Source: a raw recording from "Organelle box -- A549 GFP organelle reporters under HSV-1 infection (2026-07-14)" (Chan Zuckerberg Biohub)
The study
Live A549 human lung adenocarcinoma cells, each well carrying one GFP-tagged organelle marker, are left uninfected or given mCherry-tagged herpes simplex virus 1 (HSV-1) at MOI 3 and imaged by spinning-disk confocal. This field received virus.

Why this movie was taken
It is one of 32 infected fields (wells C3, D3) filmed with this marker, alongside 18 uninfected fields (A3, B3), in a survey of organelles during infection; it was not chosen for what it shows. Top left: GFP, labelled ATG101 (autophagosome formation sites), but the name is doubtful: the pattern matches EDC4 (P-bodies) on other plates, so lines may have been swapped. Top right: label-free phase, one plane. Bottom left: viral mCherry, which fills infected cells, one plane. Bottom right: Hoechst (DNA), one plane. GFP is a maximum projection that may miss part of the cells' depth. Six frames, at 0, 3, 6, 9, 12 and 15 h after virus addition; cells can move, divide or detach unseen between them. 0.351 µm per pixel. Fixed contrast, fluorescence at gamma 0.7; the brightest parts can saturate. No bleaching, drift or focus correction.

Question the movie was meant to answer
Do the GFP pattern, cell shape, nuclear DNA staining and mCherry signal change over 15 h after virus addition, and if so when and in which cells?

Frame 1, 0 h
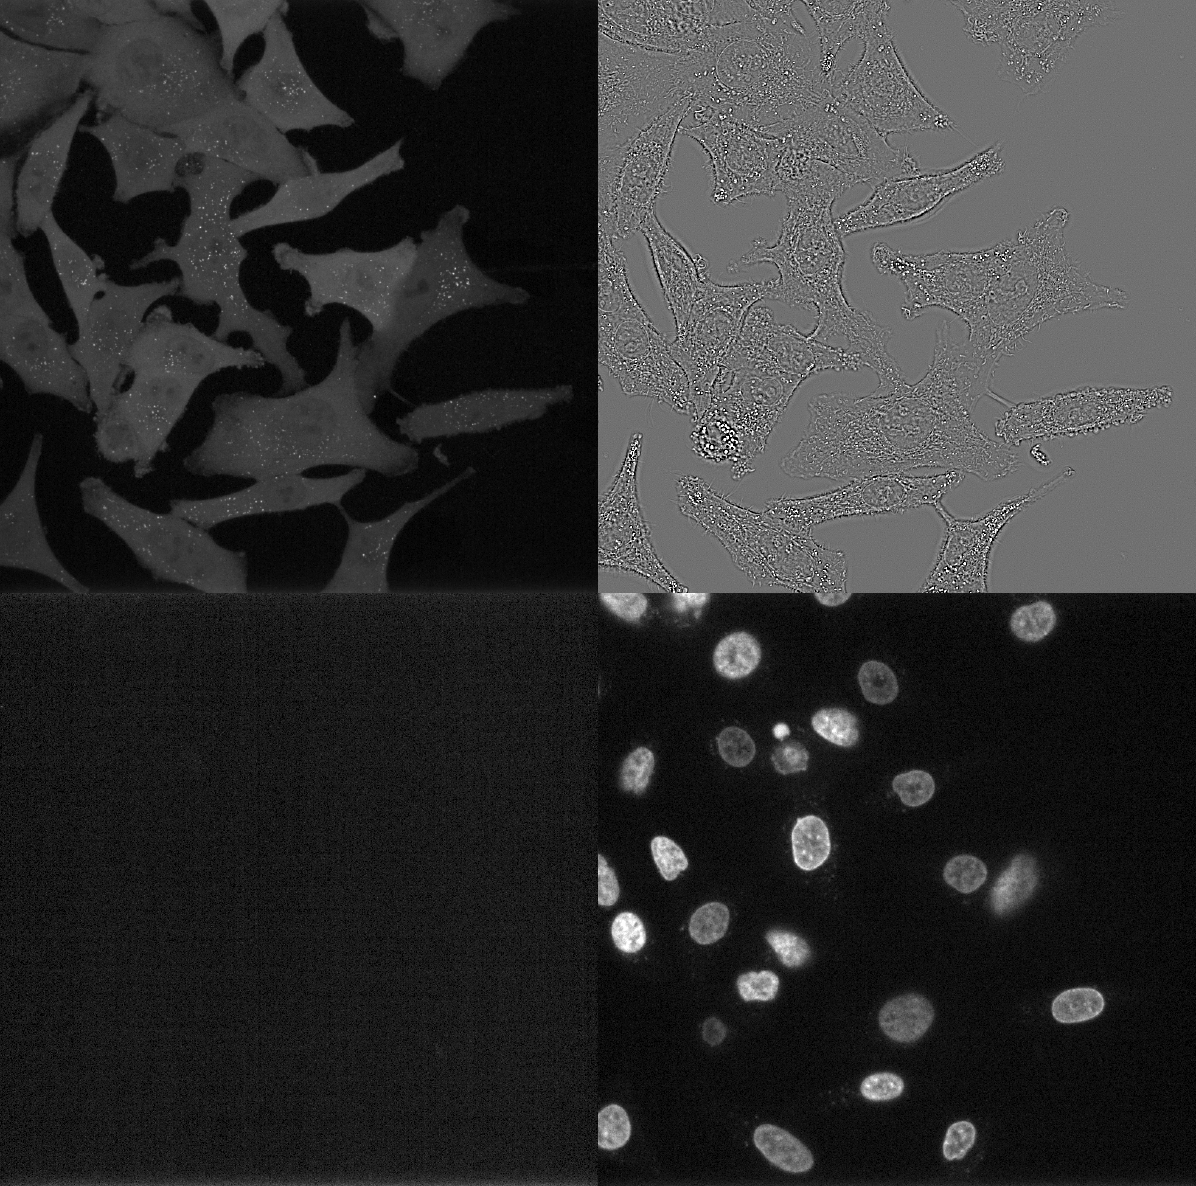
These are A549 lung carcinoma cells at the moment HSV-1 is added, and they still look like a healthy, uninfected culture. They lie flat and spread or spindle-shaped, gripping the substrate with tapered extensions, packed together on one side of the field and sparse on the other.

The GFP-tagged protein is split between a diffuse pool throughout each cell and tens of small, discrete cytoplasmic puncta, whose number varies between neighbours. If the tag is EDC4, the puncta are P-bodies, condensates of mRNA-decapping and translational repression factors; if it is ATG101, they are sites where the ULK1 complex starts autophagosomes. Many compact dots in apparently unstressed cells fit P-bodies somewhat better, but cannot settle the identity.

Most nuclei are smooth ovals with textured chromatin and dark nucleolar gaps. A small, intensely Hoechst-stained body beside an irregular nucleus is probably a dying cell or its debris, present too early to blame on the virus.

No cell shows mCherry above background, as expected before viral gene expression. In other work, HSV-1 replicates in the nucleus, displaces host chromatin, degrades host mRNA through its vhs protein and counters autophagy. The experiment asks whether the puncta, nuclei and cell shape change as mCherry appears.

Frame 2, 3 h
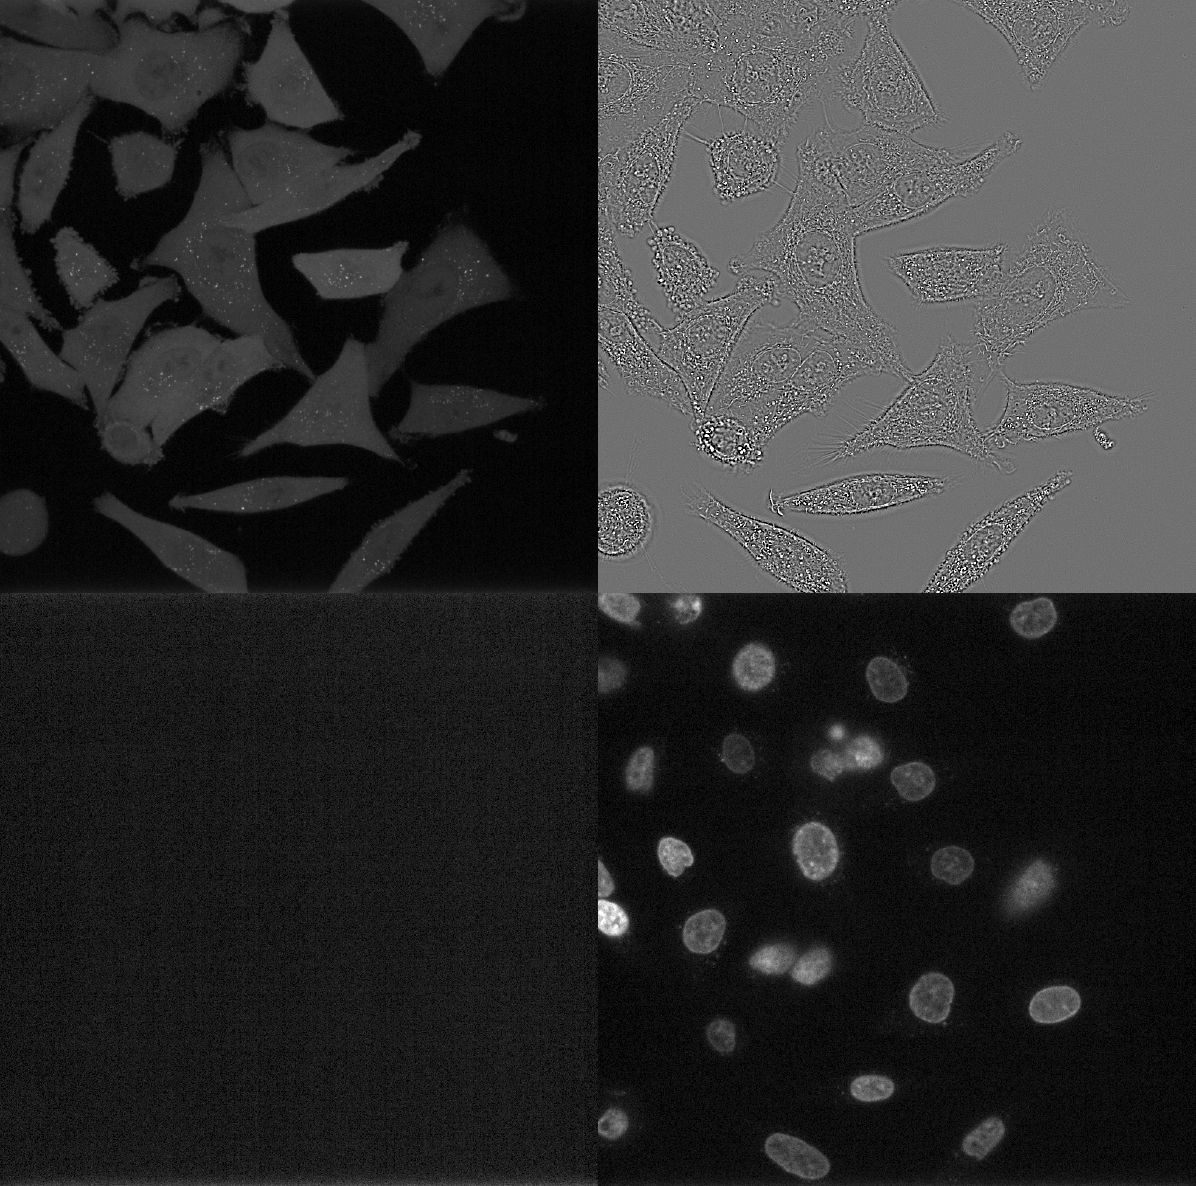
Cells are retracting and partly losing their grip before any viral mCherry is detectable. Several have drawn in their edges, opening gaps between former neighbours, and cell cover falls from about 52% to 46% of the field. The broad cell in the lower middle is now a triangle trailing fine threads, probably retraction fibres left where adhesions held. At the lower left edge, a spread cell has become a ball, yet its small nucleus shows no condensed chromosomes, which argues against mitosis.

Exposure to virus is the likely trigger, because over the same 3 h cells in two uninfected fields spread instead, from 56–60% to nearly 70% cover. Absent mCherry does not exclude infection, since the reporter may lag entry and early gene expression. A difference in inoculum or medium between wells could still contribute.

Puncta persist in many cells but are fewer in several, and the lower-left ball is nearly smooth. Hoechst is also dimmer and chromatin smoother in many nuclei, with rims still visible. Uninfected fields lose puncta over this interval too, and their Hoechst dims, if less, so neither change can be read as viral; dye loss, bleaching and focus probably contribute.

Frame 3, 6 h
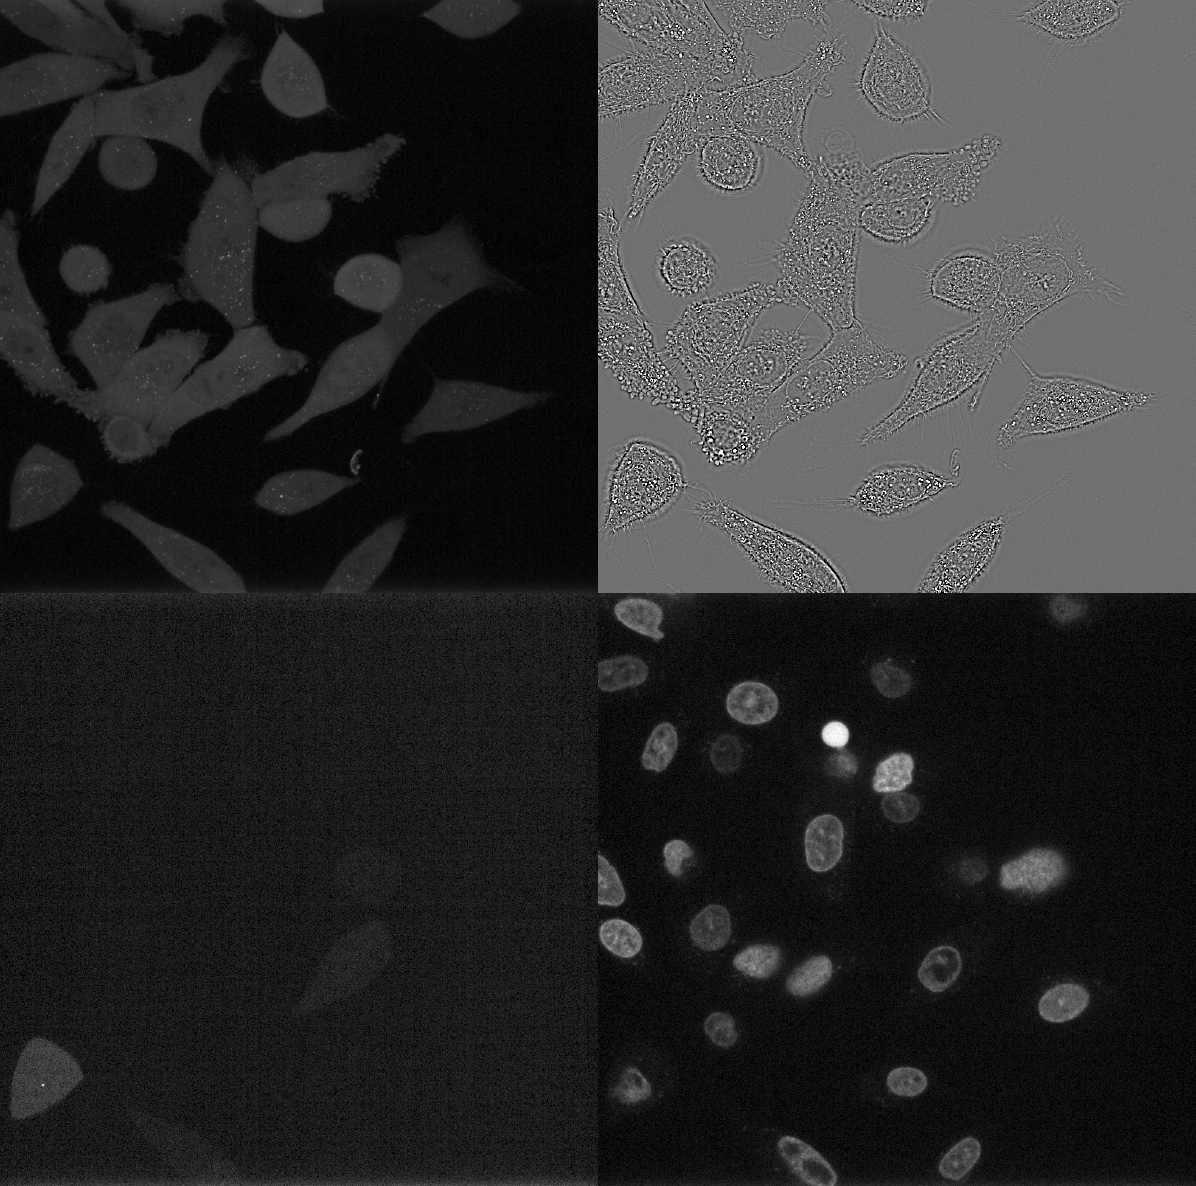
Viral gene expression is now detectable, but only in a minority of cells. mCherry is clearest in the cell at the lower left edge, and faint in the former triangular cell, the long cell below it and, barely, the newly rounded cell right of centre. In the first three, Hoechst leaves large dark gaps in the nucleus with DNA stain pushed toward the rim. The triangular cell's nucleus was evenly textured at 3 h, so this is probably host chromatin displaced by growing viral replication compartments, though no viral DNA or protein is marked there.

In the lower-left cell, the most advanced, the GFP-tagged protein has gathered into fine branching strands as well as dots. Condensates or autophagy-related structures may be strung along the cytoskeleton or membranes. The triangular cell has narrowed to a spindle with few puncta left. The rounded, faintly positive cell keeps a cluster of faint dots. Among rounded cells without mCherry, one is nearly smooth while others keep dots, so rounding or thickness may hide puncta without removing them. Spread, mCherry-negative cells keep theirs.

The lower-left cell, if it is the earlier ball, has re-spread, so its rounding at 3 h was not terminal. An intensely Hoechst-stained sphere without mCherry is probably a condensed dead nucleus.

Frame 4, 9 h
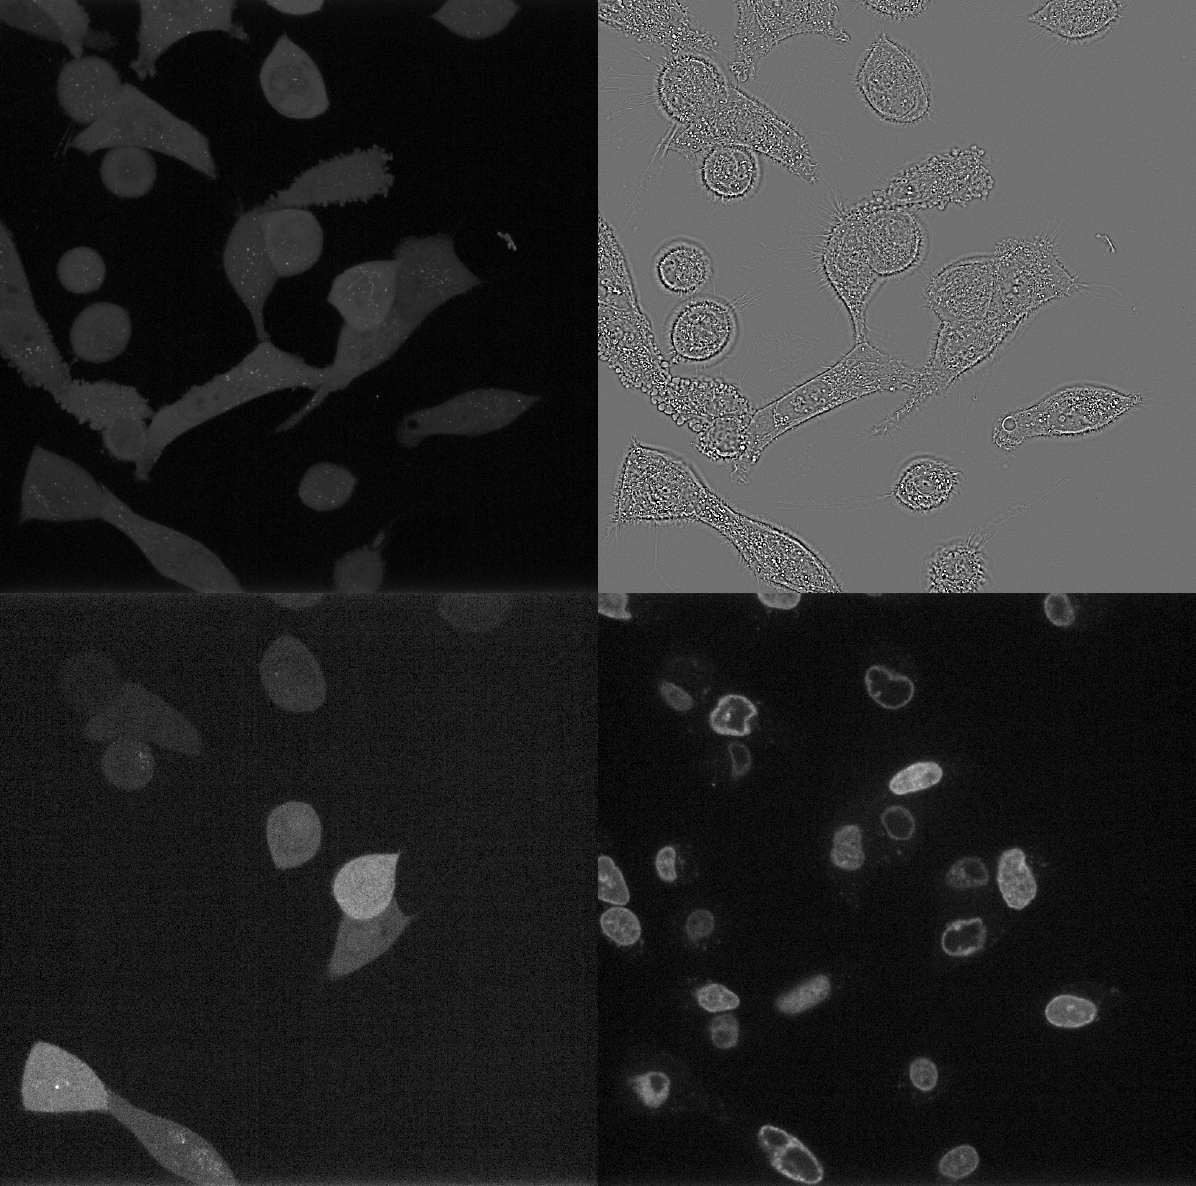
Viral gene expression has spread from a few cells to about ten and intensified in the early ones. The rounded cell right of centre rose from barely detectable to among the brightest, so onset time alone does not predict output.

Nuclear remodelling tracks mCherry. The pear-shaped cell and the large spread cell near the upper left had filled, textured nuclei at 6 h; both now show a Hoechst rim around a dark interior. The spindle's rim has become ragged. In the long cell, small mCherry clumps now lie in the nucleus's two Hoechst-poor lobes, and similar clumps lie in the nucleus of the small ball near the upper left, so viral protein is probably collecting in replication compartments. Most mCherry-negative nuclei remain textured.

Shape is less specific: a spread cell left of centre has become a ball without mCherry.

Puncta persist in spread, negative cells, but also in a rounded, faintly mCherry-positive cell near the upper left, so neither rounding nor early expression necessarily removes them. The bright rounded cell has now gained curved, branching GFP strands like those in the lower-left cell, where fewer remain. Strands in two strongly expressing cells suggest that the tagged protein is rearranged during infection, perhaps along membranes or cytoskeleton.

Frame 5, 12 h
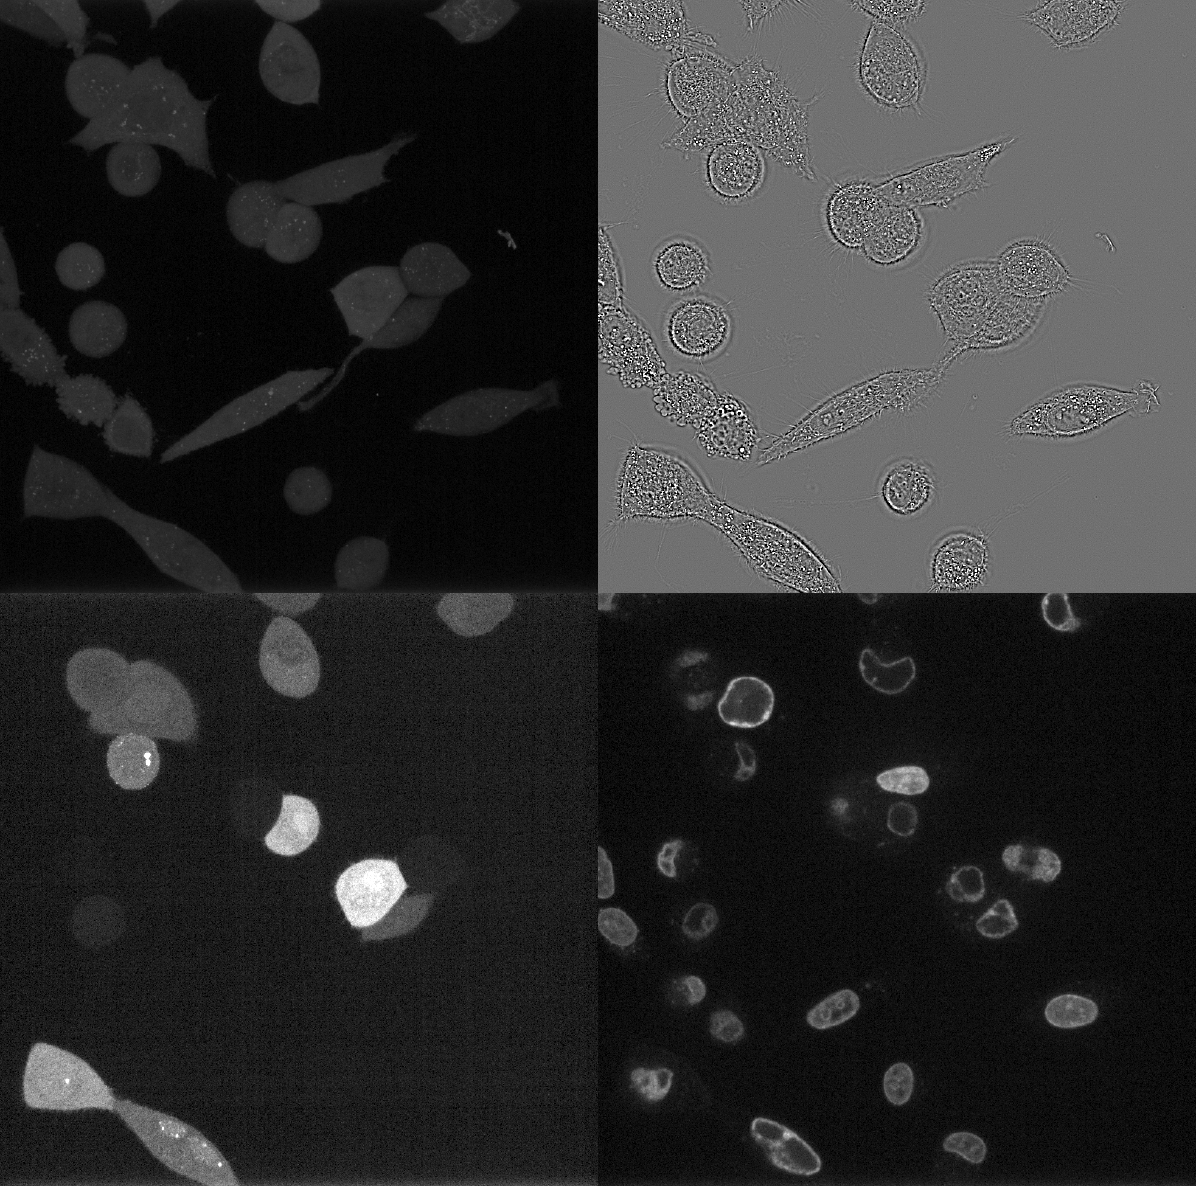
Infection is advancing at different stages across the culture. mCherry rises strongly in most cells already positive, newly appears, faintly, in three rounded cells, and is at the limit of detection in the upper of the two stacked balls at left. Viral protein favours the nucleus: the two brightest cells concentrate it there, the long cell and the upper-left ball hold bright clumps inside their nuclei, and the pear-shaped cell's nucleus outshines its cytoplasm. A rounded patch cupped by that indented nucleus is no brighter than the cytoplasm.

Host chromatin is increasingly marginalised. The large upper-left cell's ragged nucleus is now a smooth Hoechst ring, and its cross-section has grown from about 230 to 320 µm²; in Vero cells HSV-1 nuclei also enlarge by 12 h (PMC6832731). The top-right nucleus has hollowed. The central spindle's nucleus has developed dark lobes without detectable mCherry, suggesting that replication compartments can enlarge before the reporter becomes visible.

Two central cells round up with faint mCherry, while the upper-left cell spreads out despite infection and shows more prominent puncta. The bright rounded central cell beside a newly rounded one also gains dots. GFP strands have gone from the two cells that had them at 9 h, but a dense network now fills the infected cell at the top-right edge. Strands therefore form and dissolve cell by cell, at different times.

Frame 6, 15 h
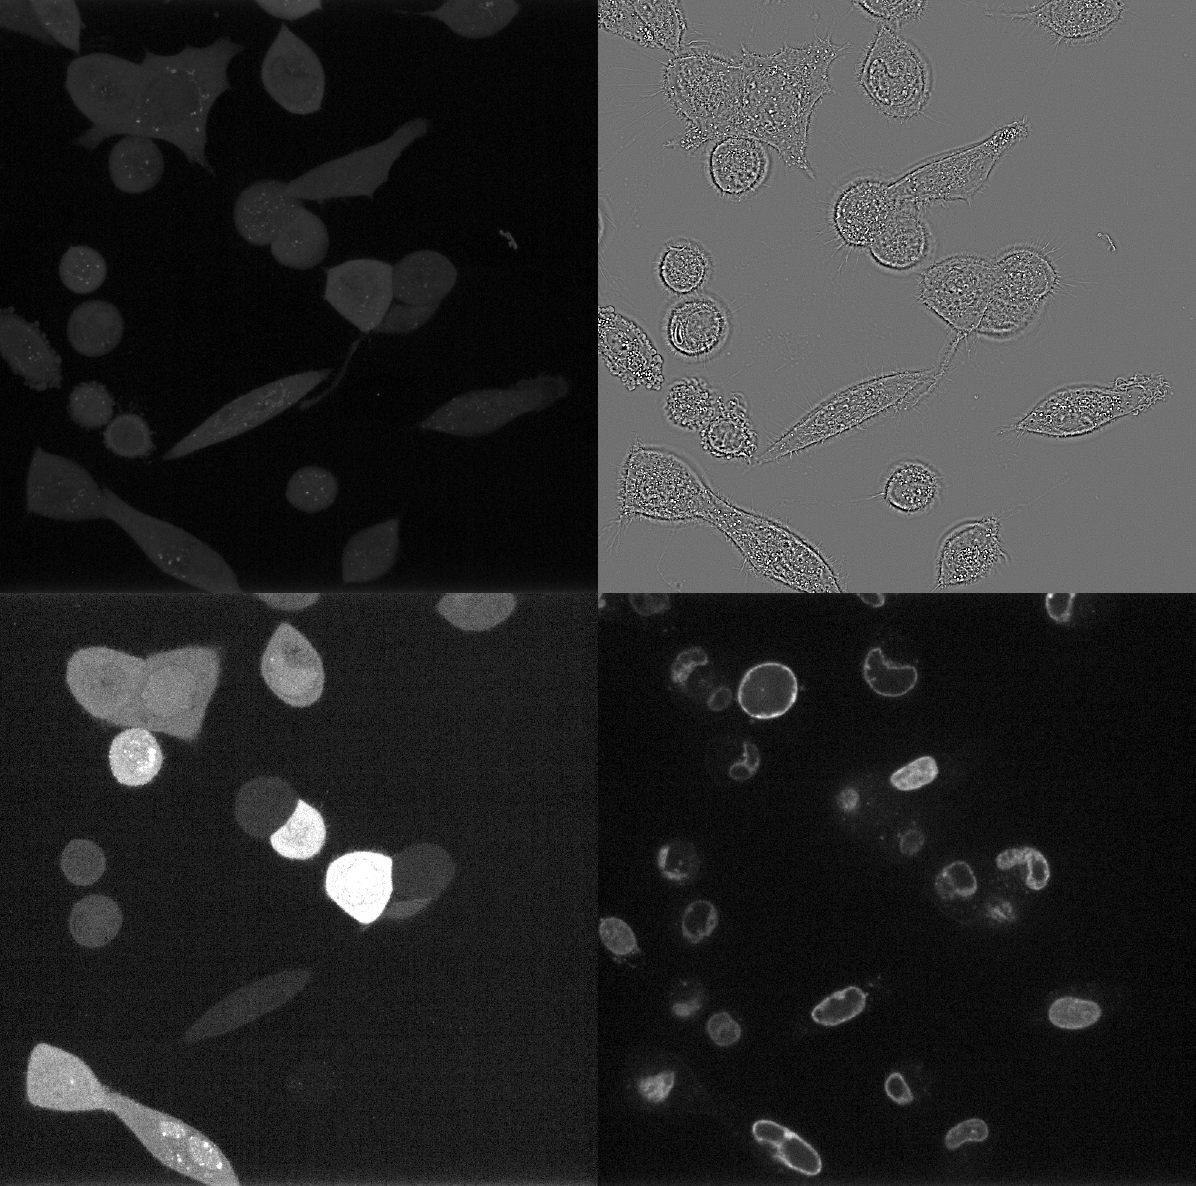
Infection continues to reach new cells while nuclear remodelling deepens. The central spindle, whose nucleus hollowed by 12 h, now has faint mCherry and a fuller Hoechst rim, supporting the idea that chromatin displacement can precede detectable reporter. In the small lower-central ball, a textured nucleus becomes a rim around a dark interior while mCherry is barely detectable. The upper ball of the stacked pair is now clearly positive, and most established cells brighten, although the lower-left cell has reached a plateau.

In the long cell, mCherry now fills the two Hoechst-poor lobes, so viral protein is probably accumulating in replication compartments. The large upper-left nucleus is still swelling, to about 390 µm² in cross-section.

The spindle's GFP has also changed abruptly, from scattered dots to fine strands running along the cell as mCherry appears. In the top-right cell the network has collapsed to a clump and a short curved piece. Strand formation thus looks like a passing stage of infection, here close to reporter onset.

Puncta remain mixed: the large upper-left infected cell keeps bright dots and short chains around its nucleus, the faint central ball shows more, and its bright neighbour fewer. Some negative cells keep textured nuclei; the lower-right ball re-spreads without mCherry, so rounding remains reversible and nonspecific.

